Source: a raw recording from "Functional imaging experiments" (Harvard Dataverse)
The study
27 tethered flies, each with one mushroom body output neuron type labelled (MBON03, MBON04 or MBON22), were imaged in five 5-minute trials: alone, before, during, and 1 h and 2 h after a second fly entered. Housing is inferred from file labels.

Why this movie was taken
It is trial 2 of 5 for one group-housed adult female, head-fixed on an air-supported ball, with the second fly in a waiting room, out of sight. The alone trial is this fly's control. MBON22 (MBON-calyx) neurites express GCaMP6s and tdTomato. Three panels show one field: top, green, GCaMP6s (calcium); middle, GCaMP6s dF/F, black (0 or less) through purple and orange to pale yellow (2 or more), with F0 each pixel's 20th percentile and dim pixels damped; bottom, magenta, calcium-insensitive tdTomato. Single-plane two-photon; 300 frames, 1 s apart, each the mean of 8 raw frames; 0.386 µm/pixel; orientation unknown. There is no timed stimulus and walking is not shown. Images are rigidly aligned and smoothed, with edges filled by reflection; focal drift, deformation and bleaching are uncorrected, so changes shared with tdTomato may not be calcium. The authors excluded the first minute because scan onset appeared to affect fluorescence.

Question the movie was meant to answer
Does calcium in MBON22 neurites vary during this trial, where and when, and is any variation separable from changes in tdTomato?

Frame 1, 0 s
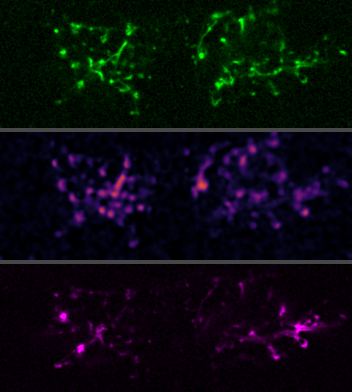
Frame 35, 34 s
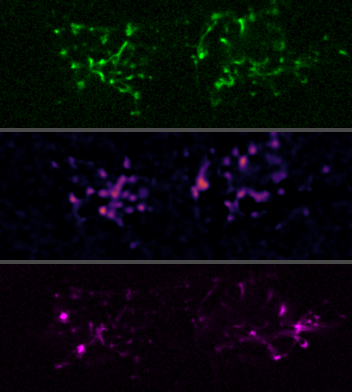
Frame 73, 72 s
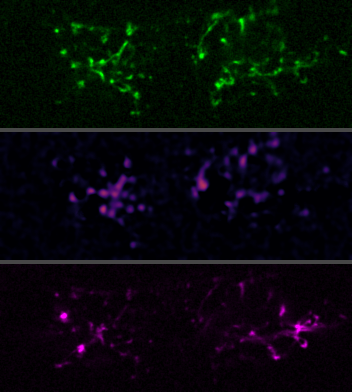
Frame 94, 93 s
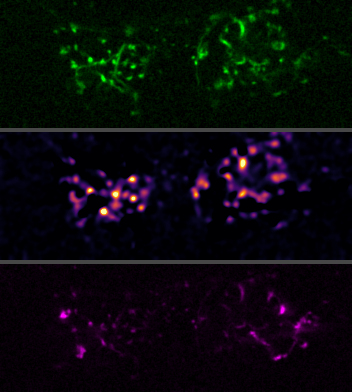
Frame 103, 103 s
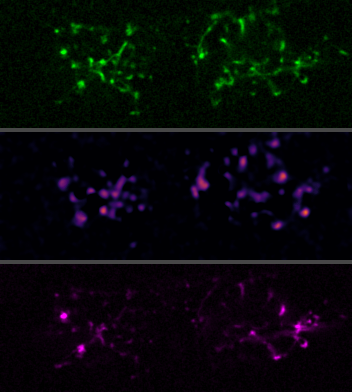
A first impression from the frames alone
Two intermingled neurite classes differ in both reporter balance and calcium behaviour. Seen: the neurites brightest in tdTomato carry the slow calcium changes, while neighbouring neurites rich in GCaMP6s but poor in tdTomato change mainly when the section shifts. The classes mix within a few micrometres: among the ring of tdTomato-poor beads, the one bead that is strong in tdTomato is hot at 8 and 103 s and weak at 85 s, like the swellings. Inference: reporter balance and activity dividing in the same way suggests two cell types, or one cell with a primary-neurite compartment and a high-resting-calcium or calcium-buffered compartment. If the quiet class is the true MBON22 dendrite, averaging the whole field would misassign the activity.

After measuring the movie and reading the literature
Two intermingled neurite sets carry separate calcium signals
In this one fly, the neurites imaged as one mushroom body output neuron fall into two interwoven sets that hold different amounts of the two fluorescent proteins; one set changes strongly in calcium in every trial, while the other is mostly steady but drops by itself once, in another trial of the same fly.

By published anatomy MBON22 is one cell per hemisphere, with dendrites in calyx, pedunculus and lateral horn and terminals in the crepine of both sides. This field shows two arbors either side of a dark middle. The first reader saw tdTomato-rich neurites varying in calcium while tdTomato-poor neighbours varied mainly with focus. That holds in this movie.

What could not be done comes first: no second fly, no single-cell labelling, no tracing, and no source paper. The identity of the cells is therefore untested.

Two reporter classes appear in 5 of 5 trials of this fly, with tdTomato/GCaMP ratios 5- to 7-fold apart and the same map each time. About 9-11 ROIs per movie are intermediate, as mixing in one plane would give. In the main movie, at frames matched for tdTomato appearance, all 18 tdT-rich ROIs fall, to a median of 0.43, while the 45 tdT-poor ROIs stay at 1.00. Activity of distant ROIs recovers reporter class in 306 of 313 ROI measurements, on about 60 structures measured five times; five of the seven failures are in the main movie, where the tdT-poor class has little signal. The tdT-rich trace is shared by both arbors in every trial (0.91-0.99 without any focus model).

The tdT-poor class is mostly quiet, but not fixed. In the alone trial, at 138-152 s, its GCaMP is 0.73 against 1.04 in 40 frames with identical tdT-poor-class tdTomato, 14 of 14 frames below the lowest of those 40, in both arbors, while the tdT-rich class rises. This is one event in one of five trials. Elsewhere its small signals covary with its tdTomato (0.55-0.84), its raw left-right correlation is -0.09 in the during trial, and the tdTomato model predicts held-out data poorly; those signals are not secure.

So two separate sources is the best reading (85%); a fixed buffered or saturated compartment is contradicted, a compartment with a different set point is not (12%). Between two cell types (47%) and the left and right MBON22 (38%), symmetric territories favour the former, weakly, since the plane's tilt is unknown. Alignment on tdTomato, smoothing and frame averaging could blur the classes but not produce a 57% fall beside no change.

The nearest physiology is larval: homologous left and right MBONs can carry different odour signals. What is new is the adult case, in one fly. Its practical meaning was measured: the tdT-rich class gives 22% of masked GCaMP in this movie, yet the mask mean follows it at 0.93; in the alone trial the mean follows the other class at 0.85. A whole-mask average of mine therefore changes source between trials; whether the authors' masks do is unknown. Imaging both cell bodies or primary axons, or multicolour labelling of the driver, would decide.

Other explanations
1) One cell type with two compartments (the first reader's alternative): about 12%. For: symmetric lateral/medial territories; tdT-poor class is quiet in most trials; thick trunk is tdT-rich; only 1 secure tdT-poor event argues against it. Against: that event moves opposite to the tdT-rich class; class does not follow calibre, as beads, swellings and trunk are tdT-rich while a thick oblique branch is tdT-poor; left and right cells would need near-identical traces within a compartment. A fixed buffered or saturated state is contradicted by the 27-30% drop; a different set point is not. 2) Section shift alone: <2% for the tdT-rich changes. It dominates raw variance (GCaMP PC1 vs tdT PC1 r = 0.98; 62% of pixel variance), but tdT-matched frames differ by 57% in one class, 0% in the other. 3) Processing: rigid alignment on tdTomato (dominated by one class), smoothing, 8-frame averaging and 8-bit gamma could blur classes together and add shared motion, but could not make one class fall to 0.43 with its neighbours at 1.00, nor make two ratios from one. Axial blur in a single plane can mix classes and probably makes the intermediate ROIs. 4) tdTomato bleed-through into GCaMP: excluded for tdT-rich (tdT SD 0.008 vs GCaMP 0.20). GCaMP bleed-through into the dim tdT of the tdT-poor class is possible. 5) Scan onset: tests begin at 60 s or later, except the ring-bead check (frames 1-90). 6) Common drive: zero-lag 0.25-0.28 at 1 h and 2 h, partial at most.

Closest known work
Nearest for function, passages opened: PMC12889419 (larval mushroom body preprint): homologous left and right MBONs range from lateralised to symmetric in odour responses; MBON-a1 is biased to its own side although it has terminals in both hemispheres. Same: two cells of one MBON type can differ in calcium. Differs: larva, odour-evoked. Nearest for anatomy, passages opened: PMC4273437 (Aso 2014): MBON-22 = MBON-calyx = MB-CP1, one per hemisphere, lines MB622B and MB242A, bilateral crepine terminals; no physiology. Left as new: in one adult fly, neurites recorded as MBON22 divide into two reporter-ratio classes with separate activity. Others: PMC7909955 (passages opened) lists MBON22, no activity. PMC4273436 (passages opened): MB242A drives MBON-calyx; behaviour, no such imaging. PMC10945696 and PMC11778931 (opened, no match for MBON22). PMC7582864 (passages opened): group rearing raises Kenyon-cell activity reporter. PMC10225628 (abstract only): larval calyx MBONs and odour intensity.

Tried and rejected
Whole-frame components: dominated by focus. Pixel residual PCA: sign of loading flips in alone and 2 h, where both classes move; replaced by class ROIs. The 2 h tdT-poor dip at 143-149 s: tdT falls to 0.92 with GCaMP 0.87, not claimed as calcium. "Opposed" activity as a general rule: zero-lag correlations lie between -0.3 and +0.3 and change sign with the model; only the single alone event is opposed. Lagged correlation (0.46-0.52 at 26-30 s in two movies): at or near the edge of the range, null unreliable for drifting traces, not claimed but not excluded as a delayed coupling. Focus model including dim-class tdT and held-out blocks: generalises poorly (R2 -0.15 to 0.54), so the model is not the main evidence.

